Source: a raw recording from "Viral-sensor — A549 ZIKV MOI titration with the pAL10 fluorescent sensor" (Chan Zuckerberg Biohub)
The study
Live A549 human lung adenocarcinoma cells carrying the fluorescent Zika-virus sensor pAL10 were filmed in an uninfected control well and in wells given Zika virus at MOI 0.2, 1 or 5, with 16 fields per condition. It is part of a viral-sensor timelapse effort.

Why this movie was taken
It is one field of the MOI 5 well (04), not chosen for what it shows. Left: confocal fluorescence, white = pAL10. Right: label-free phase of the same field, one plane. From general knowledge, not the record, sensors of this kind are anchored in the endoplasmic reticulum and are designed to move into the nucleus when cut by the viral protease. There are 100 frames, 30 min apart, 0 to 49.5 h after the first frame; time since infection is not recorded. Scale 0.412 µm per pixel. Fluorescence is a projection that may not span the whole cell depth, shown at gamma 0.7 with fixed contrast; the brightest parts can saturate. Bleaching, drift and focus are uncorrected. Fields of one well may overlap, so they are not independent replicates.

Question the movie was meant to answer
Do the sensor's brightness and location within cells, and the cells' appearance in phase, change over time at MOI 5, and if so when and in which cells?

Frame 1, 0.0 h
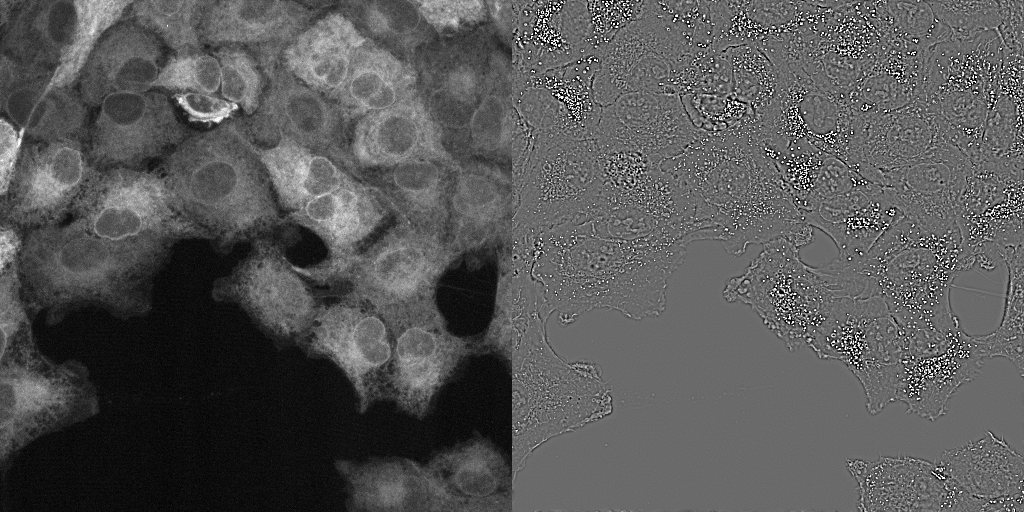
These A549 cells, derived from human lung epithelium, form a patchy sheet, and most hold pAL10 where an uncut sensor should be: in the endoplasmic reticulum (ER). The sensor fills a fine cytoplasmic meshwork and outlines many nuclei, as expected because the outer nuclear membrane is continuous with the ER. The nuclear interiors are darker than the surrounding cytoplasm, though not as dark as the cell-free area; that residual signal could be a little free sensor or light from ER above and below the nucleus.

Zika virus, in general, translates its polyprotein at the ER, and its NS2B-NS3 protease cuts it there while the virus remodels those membranes for replication. Cleavage of a sensor of this type should release the reporter into the nucleus, so the experiment asks which cells make that switch, when, and whether they then sicken.

For now no cell shows a clearly nucleus-dominant signal, so there is no evident protease activity, although infection may already be under way. Brightness differs between neighbours, probably through unequal expression. One compact, very bright crescent-shaped cell may be stressed or dying, from an unknown cause. Elsewhere cells are flat and spread, with thin ruffled lamellipodia along the free edge. Phase-dense granules, perhaps lipid droplets or other vesicles, crowd some cells, giving a baseline for later change.

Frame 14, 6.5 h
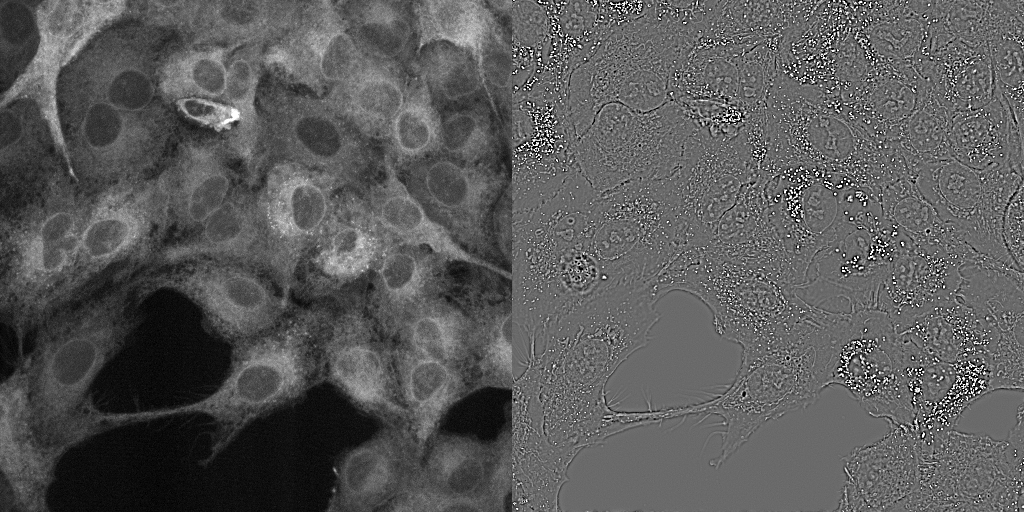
The culture is still growing and moving, with no clear sign of viral protease activity: pAL10 stays in the ER meshwork and around nuclei, whose interiors remain darker than the cytoplasm. At least three cells divide. One is rounded at 1 h and another at 2 h, each giving two daughters within about an hour, and a third near the gap divides between 3 and 4.5 h; their daughters spread and rebuild sensor-outlined nuclei. Brief rounding and brightening here therefore reflect mitosis, not infection.

Meanwhile a cell from the left crawls through the open space, probably by actin-driven protrusion and rear detachment, ending with a long trailing process that borders a gap narrowed by its neighbours.

The very bright compact cell has neither respread nor clearly disintegrated. By 6.5 h one central cell has contracted, with punctate sensor and an irregular nucleus. It could be stressed, virus-altered or entering mitosis; its next hours should discriminate.

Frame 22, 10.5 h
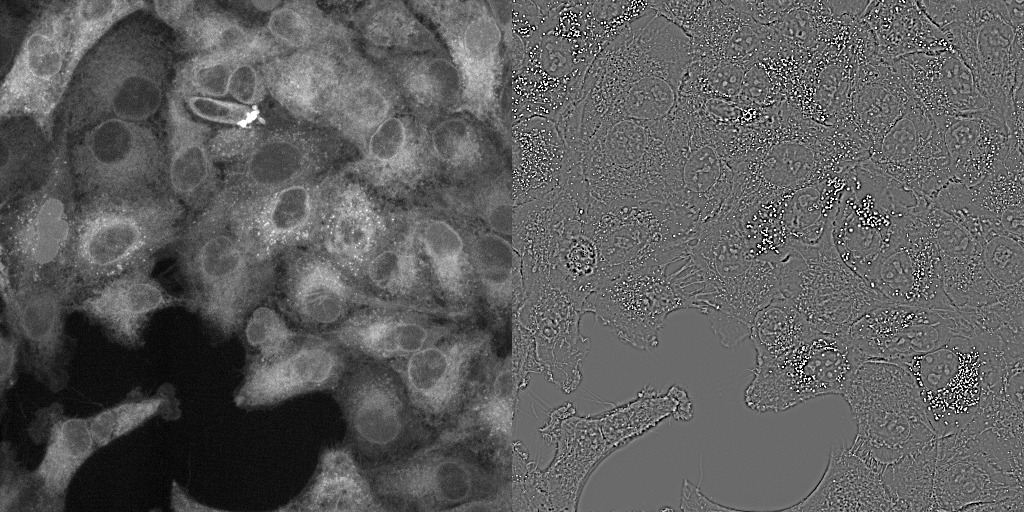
The first likely viral-protease switch appears in the left-hand cell with the lobed nucleus. At 9.5 h pAL10 still surrounds its darker nuclear lobes; by 10 h it fills them evenly, and by 10.5 h they match or outshine a dimming cytoplasm. The nucleus keeps its outline and the cell stays flat, so this is not mitosis. Cleavage freeing the reporter from the ER is the simplest reading, though nonspecific proteolysis remains possible. Most neighbours still hold ER-type sensor.

The contracted central cell has respread without dividing, which argues against mitosis; its sensor puncta persist, with others in adjacent cells, and might reflect ER remodelling or stress.

Migration and division continue. The crawler of the first hours joins the sheet across the gap by about 8 h, its tail thinning to a tether. A second cell, which entered from the lower left at about 7 h, then rounds up by 10 h, leaving retraction fibres, and two adjacent nuclei at 10.5 h suggest it has divided. A gap-edge cell also rounds at 8.5 h and yields two respreading daughters by 10 h. The bridge across the gap is lost, so the opening reflects tether release and rounding rather than evident cell death.

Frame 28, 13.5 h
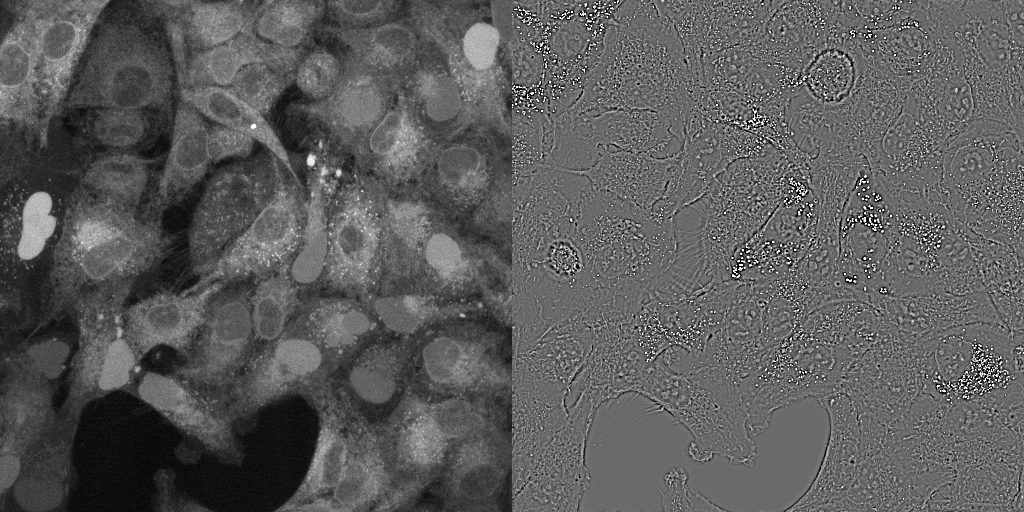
Viral protease activity probably now spreads through the sheet, since pAL10 moves from ER to nucleus in roughly a dozen cells at staggered times. The first switched cell keeps brightening in its lobed nucleus as its cytoplasm dims to scattered puncta, consistent with continuing cleavage and import. A cell at the upper right and another further down that side fill their nuclei by about 11.5 h. The stagger probably reflects different entry times, viral doses or replication rates.

The division of the lower-left cell beside the gap is confirmed: its daughters first show rimmed nuclei, then both fill between about 11.5 and 12.5 h. This delay argues against sensor trapped during mitosis and suggests a shared inherited infection.

Switched cells mostly stay flat, and the daughters keep moving and help narrow the gap. At least two other cells divide, at about 11–12 h and 13–13.5 h, so proliferation continues. A large, pale central cell whose nucleus had evenly filled by about 12 h loses that nuclear signal at 13.5 h as it contracts, perhaps entering mitosis. The compact bright cell elongates around a still-dark nucleus while its bright material shrinks, weakening the earlier suggestion that it was dying.

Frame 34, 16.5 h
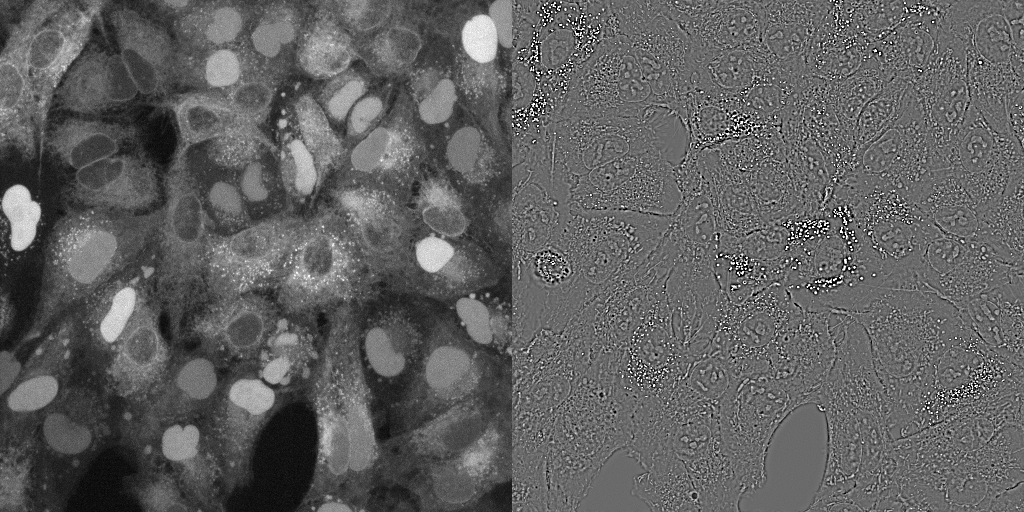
Viral protease activity probably now reaches more than half of the sheet. The left-hand cell beneath the first responder shows the sequence: pAL10 in its ER patch and nuclear rim at 13.5 h, a nuclear interior filling by 15–15.5 h, then by 16.5 h a bright nucleus with cytoplasmic puncta. The switch thus takes roughly 2 h, consistent with gradual cleavage and import.

Division alone does not cause it. A large upper-left cell divides between 14 and 15 h, and its daughters keep dark, rimmed nuclei. The pale central cell, by contrast, had already filled its nucleus before it dispersed its sensor at 13.5 h; it splits by 14–14.5 h and both daughter nuclei refill by about 15 h, so its freed reporter is carried through mitosis and reimported.

Some switched nuclei change shape. One near the gap becomes deeply lobed from 14.5 h, and others are kidney-shaped around a juxtanuclear patch of sensor, possibly indented by replication membranes, since Zika concentrates ER beside the nucleus in other cells (PMC10754076). Another breaks into rounded bodies from 15 h, perhaps early death, though phase shows no clear rounding or blebbing.

Granular, puncta-rich central cells still exclude sensor from their nuclei, so puncta do not mark imminent switching. The formerly compact cell has spread around its dark nucleus, further arguing against death.

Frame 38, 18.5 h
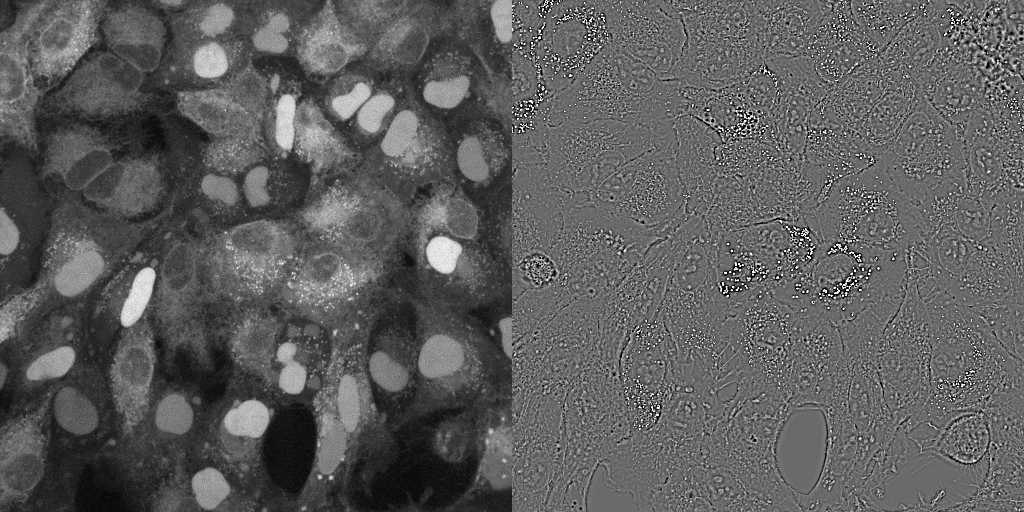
Infected cells probably now begin to be lost as viral protease activity continues. At the upper-right edge, the cell with one of the brightest nuclei still holds its sensor at 17.5 h, but by 18 h that signal is gone and coarse, rough phase texture occupies the same place. This could be membrane rupture releasing freed sensor, or detachment out of focus; either way, it is abrupt compared with the roughly 2 h switch.

Most other switched cells stay flat. Several, including the paired upper nuclei and the two cells beside the oval gap, show stronger nuclear sensor, implying continued import. A lower-right cell retracts and rounds up at 18–18.5 h on retraction fibres, so it is either entering mitosis or dying.

A lower-left nucleus is C-shaped at 17 h and smooth by 17.5 h, and its lobed neighbour also smooths. Such reversible deformation weakens the earlier idea of stable indentation by replication membranes. The granular central cells still exclude sensor from their nuclei.

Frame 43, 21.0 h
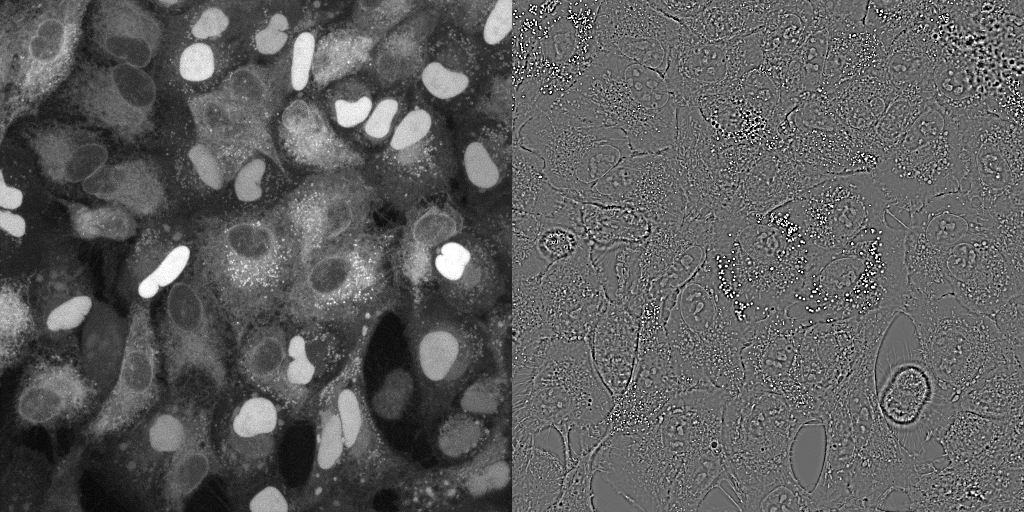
Protease-positive cells still enter mitosis. The first responder, now at the left edge, spreads its pAL10 dimly through a rounded cell at 19 h, and by 20.5 h two bright daughter nuclei appear there. Freed sensor probably disperses at nuclear envelope breakdown and is then reimported. The lower-right cell that had rounded is flat again by 20 h beside paired nuclei, so division is likelier than death.

Three other switched cells abruptly spread their nuclear sensor through the cell: two on the left by 20 h and one at the new gap by 20.5 h. The gap cell is smooth and round at 21 h, so it is probably mitotic. The upper left-hand cell contracts around a dark central zone that excludes sensor at 20.5 h and is more compact at 21 h. That dark zone could be condensed chromosomes, so mitosis is likelier than leakage, although neither cell has visibly divided yet.

Most remaining switched nuclei brighten or hold, and several become bent or notched. The granular central cells and the undivided-looking, rimmed upper-left nuclei still exclude sensor.

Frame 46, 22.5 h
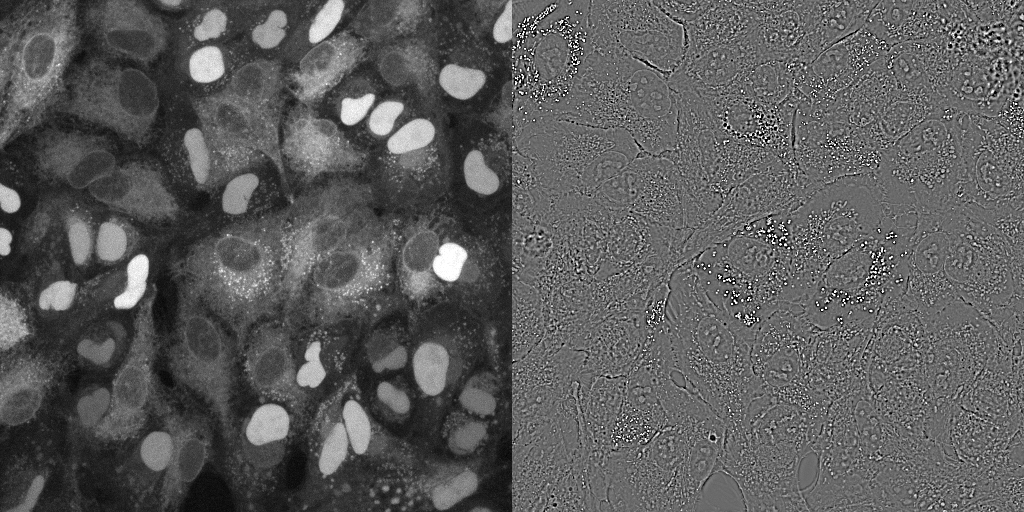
Freed sensor in the dispersing cells was released by mitosis rather than by damage. The round gap cell at 21 h has flattened by 21.5 h with two faint nuclei, which fill distinctly by 22–22.5 h as its daughters spread and close the gap. The dim left-hand cell likewise gives way to two heart-shaped or notched nuclei by 22 h. The contracted cell above it appears as two adjoining cells at 21.5 h, and both nuclei fill by 22–22.5 h.

The sequence fits envelope breakdown, partition of the cleaved reporter, then reimport into rebuilt nuclei within about an hour. Dimmer daughters may reflect this sharing or unfinished import. Thus viral protease activity, if that is the cause, has not blocked division or nuclear import in these cells.

A left-hand nucleus becomes notched while retaining sensor, and the brightest elongated one bends. The granular central cells remain unswitched, and no new switch is clear among the other rimmed nuclei.

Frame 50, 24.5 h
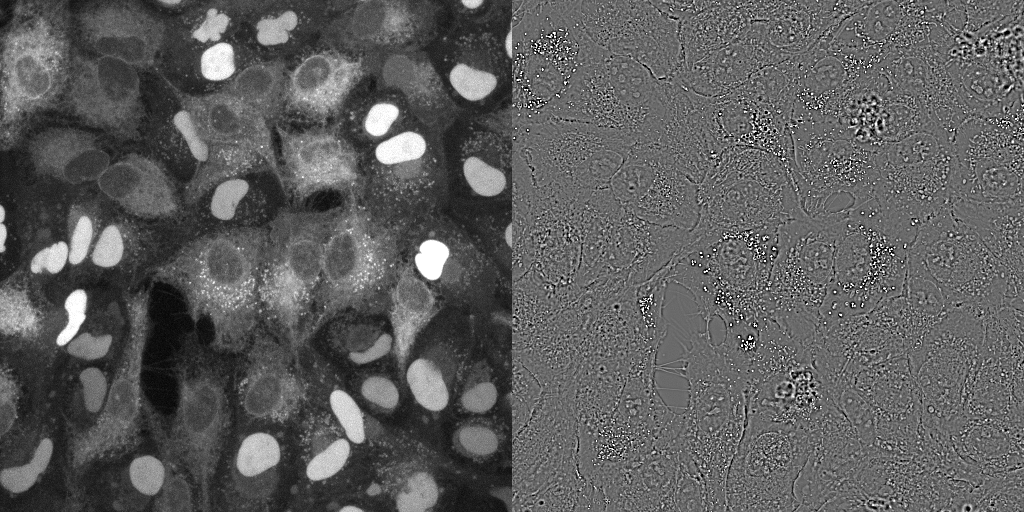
Loss of protease-positive cells now becomes a repeated event. In the lower centre, the cell whose nucleus broke into rounded bodies at 15–17 h, and then settled into two joined lobes, is still bright at 23 h, fades by 23.5 h and has lost its sensor by 24 h, when a coarse, contracted phase clump occupies its place. It therefore survived about 8 h after that nuclear fragmentation. The leftmost of three upper nuclei disappears even faster, between 24 and 24.5 h, and a similar clump appears there. The clumps stay within the sheet, as does the earlier one at the upper right, so membrane rupture releasing soluble sensor is likelier than detachment. In the lower cell, dimming precedes obvious collapse, consistent with leakage first. Viral cytopathic death is a reasonable guess, but the mode is unknown.

Retraction reopens the left-hand gap from 23 h, leaving thin fibres between cells. Unswitched cells border it, so this is probably motility or tension rather than infection damage. The granular central cells still exclude sensor from their nuclei, and most other switched nuclei persist.

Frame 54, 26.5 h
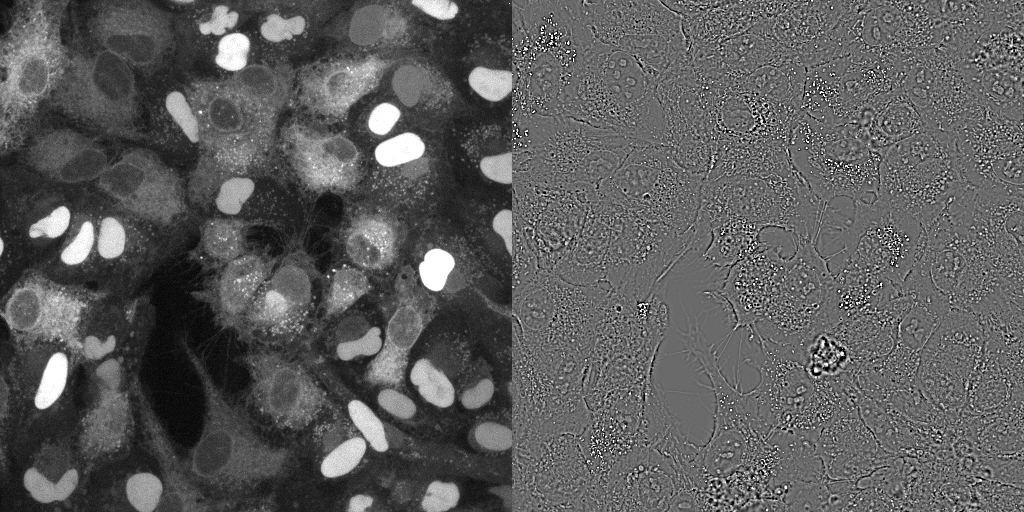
Mitosis now reaches the granular central cells, which still show no nuclear sensor. The left one is flat at 25.5 h. By 26 h it has contracted on retraction fibres, with puncta ringing a dark, plate-like zone, probably condensed chromosomes excluding sensor, and by 26.5 h two small cells occupy its place. The right one is pinched like an hourglass at 26 h and gives two bodies by 26.5 h. Puncta pass into the daughters, so whatever they are, they have not prevented division. The left cell's rounding largely explains the wider gap. Between these pairs, the middle cell's nucleus begins to fill, perhaps an early switch, as does a dim upper-right nucleus.

Loss of protease-positive cells continues: a bright lower nucleus vanishes between 24.5 and 25 h, a coarse phase clump appears there and a bare space opens beside it, which neighbours cover by 26.5 h. Earlier remains compact or, at the upper site, largely clear. Sudden sensor loss with collapse again suggests membrane rupture.

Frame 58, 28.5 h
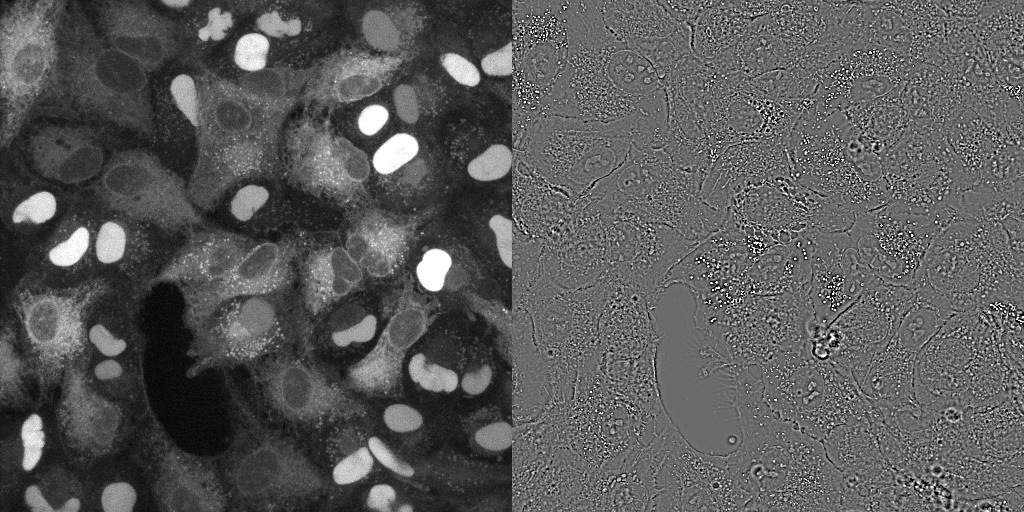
The granular central cells have completed division and keep pAL10 out of their rebuilt nuclei. The left pair spreads by 27 h, both pairs show sensor-rimmed, dark nuclei by about 27.5–28 h, and the puncta remain in their cytoplasm. Unlike the switched daughters, which reimported freed reporter, these cells probably contain little cleaved sensor, so mitosis alone does not cause the switch. The middle cell's nucleus stays only modestly filled beside a bright juxtanuclear patch, consistent with a weak or slow switch.

Another protease-positive cell is probably lost: a bright nucleus at the lower right disappears by about 27 h, and coarse phase material appears near its site, again consistent with rupture. Most other switched nuclei persist. The elongated left-hand nucleus bends, then develops several constrictions by 28.5 h while retaining sensor, so deformation has not yet brought leakage.

Unswitched cells beside the gap withdraw processes and form smoother borders, reshaping the opening without evident death there.

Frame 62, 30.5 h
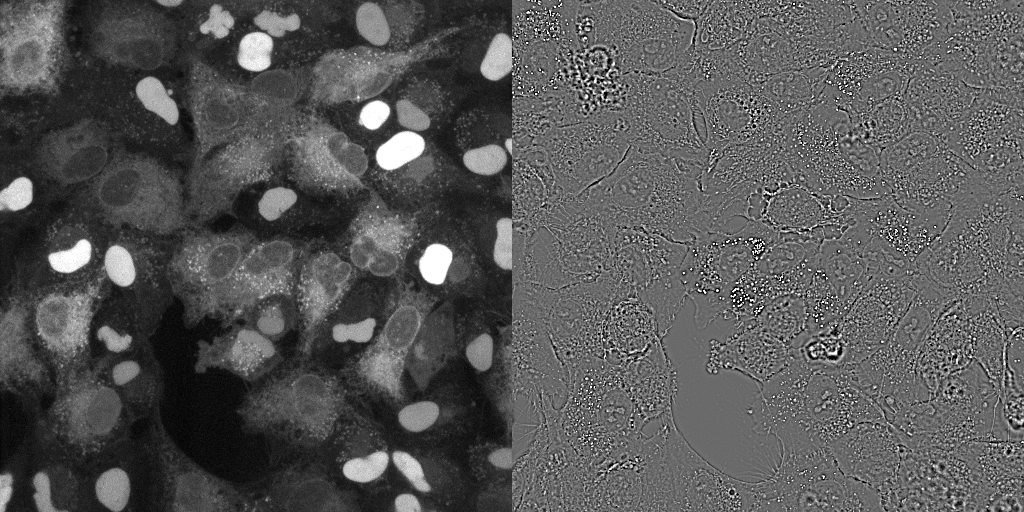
The middle central cell divides, carrying its small pool of freed sensor through mitosis. By 29 h its modest nuclear signal has evened out with the cytoplasm, consistent with nuclear envelope breakdown. At 29.5 h it has contracted on retraction fibres, which widens the gap. It splits around 30 h, and by 30.5 h both daughter nuclei are filled, supporting a weak switch rather than light from overlying ER.

Viral protease activity probably also begins in a lower-left cell, whose nucleus goes from slightly darker than its cytoplasm at 28.5 h to modestly brighter by 30–30.5 h.

Cell loss is no longer confined to protease-positive cells. A large upper-left cell still holds ER-type sensor around a dark nucleus at 29 h, but by 29.5 h it has collapsed into blebbed, bubbly fragments. This suggests apoptosis-like death, from undetected infection, bystander stress or an unrelated cause.

A lower-right switched nucleus disperses its sensor by 30.5 h; mitosis and leakage both remain possible.

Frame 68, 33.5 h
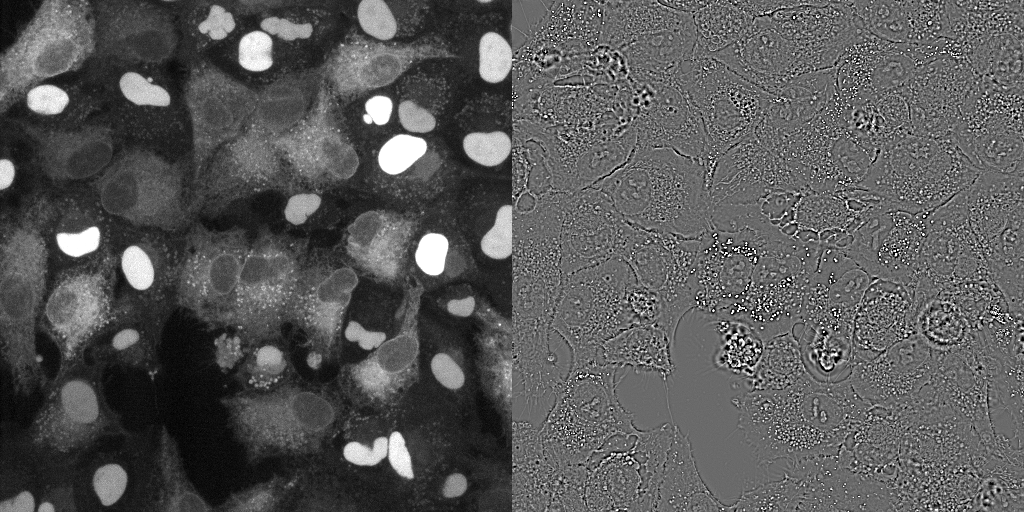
Protease-positive cells continue to be lost, and a strong sensor signal is not a prerequisite. The left daughter of the weakly switched central cell loses its nuclear signal between 32 and 32.5 h, contracts, and by 33.5 h is a blebbed clump with only puncta left. It dies within about 3 h of division, while its sister keeps a compact, filled nucleus. Another lost cell also comes from a switched mother: one of the paired left-hand daughters with heart-shaped nuclei, born near 21–22 h, becomes increasingly constricted. It holds freed sensor in ragged pieces at 32.5–33 h, then loses it by 33.5 h, when a coarse phase clump appears there, so progressive deformation preceded probable rupture. Its sister keeps a smooth, oval, filled nucleus beside it.

The lower-right disperser loses its sensor and remains a round, granular body without visible daughters, which favours leakage and death over mitosis.

Deformation is not always fatal: a switched cell moving in from the left has a deeply indented nucleus at 33 h that is oval again by 33.5 h. The lower-left nucleus now clearly outshines its cytoplasm, confirming its switch. Most ER-type cells remain unswitched.

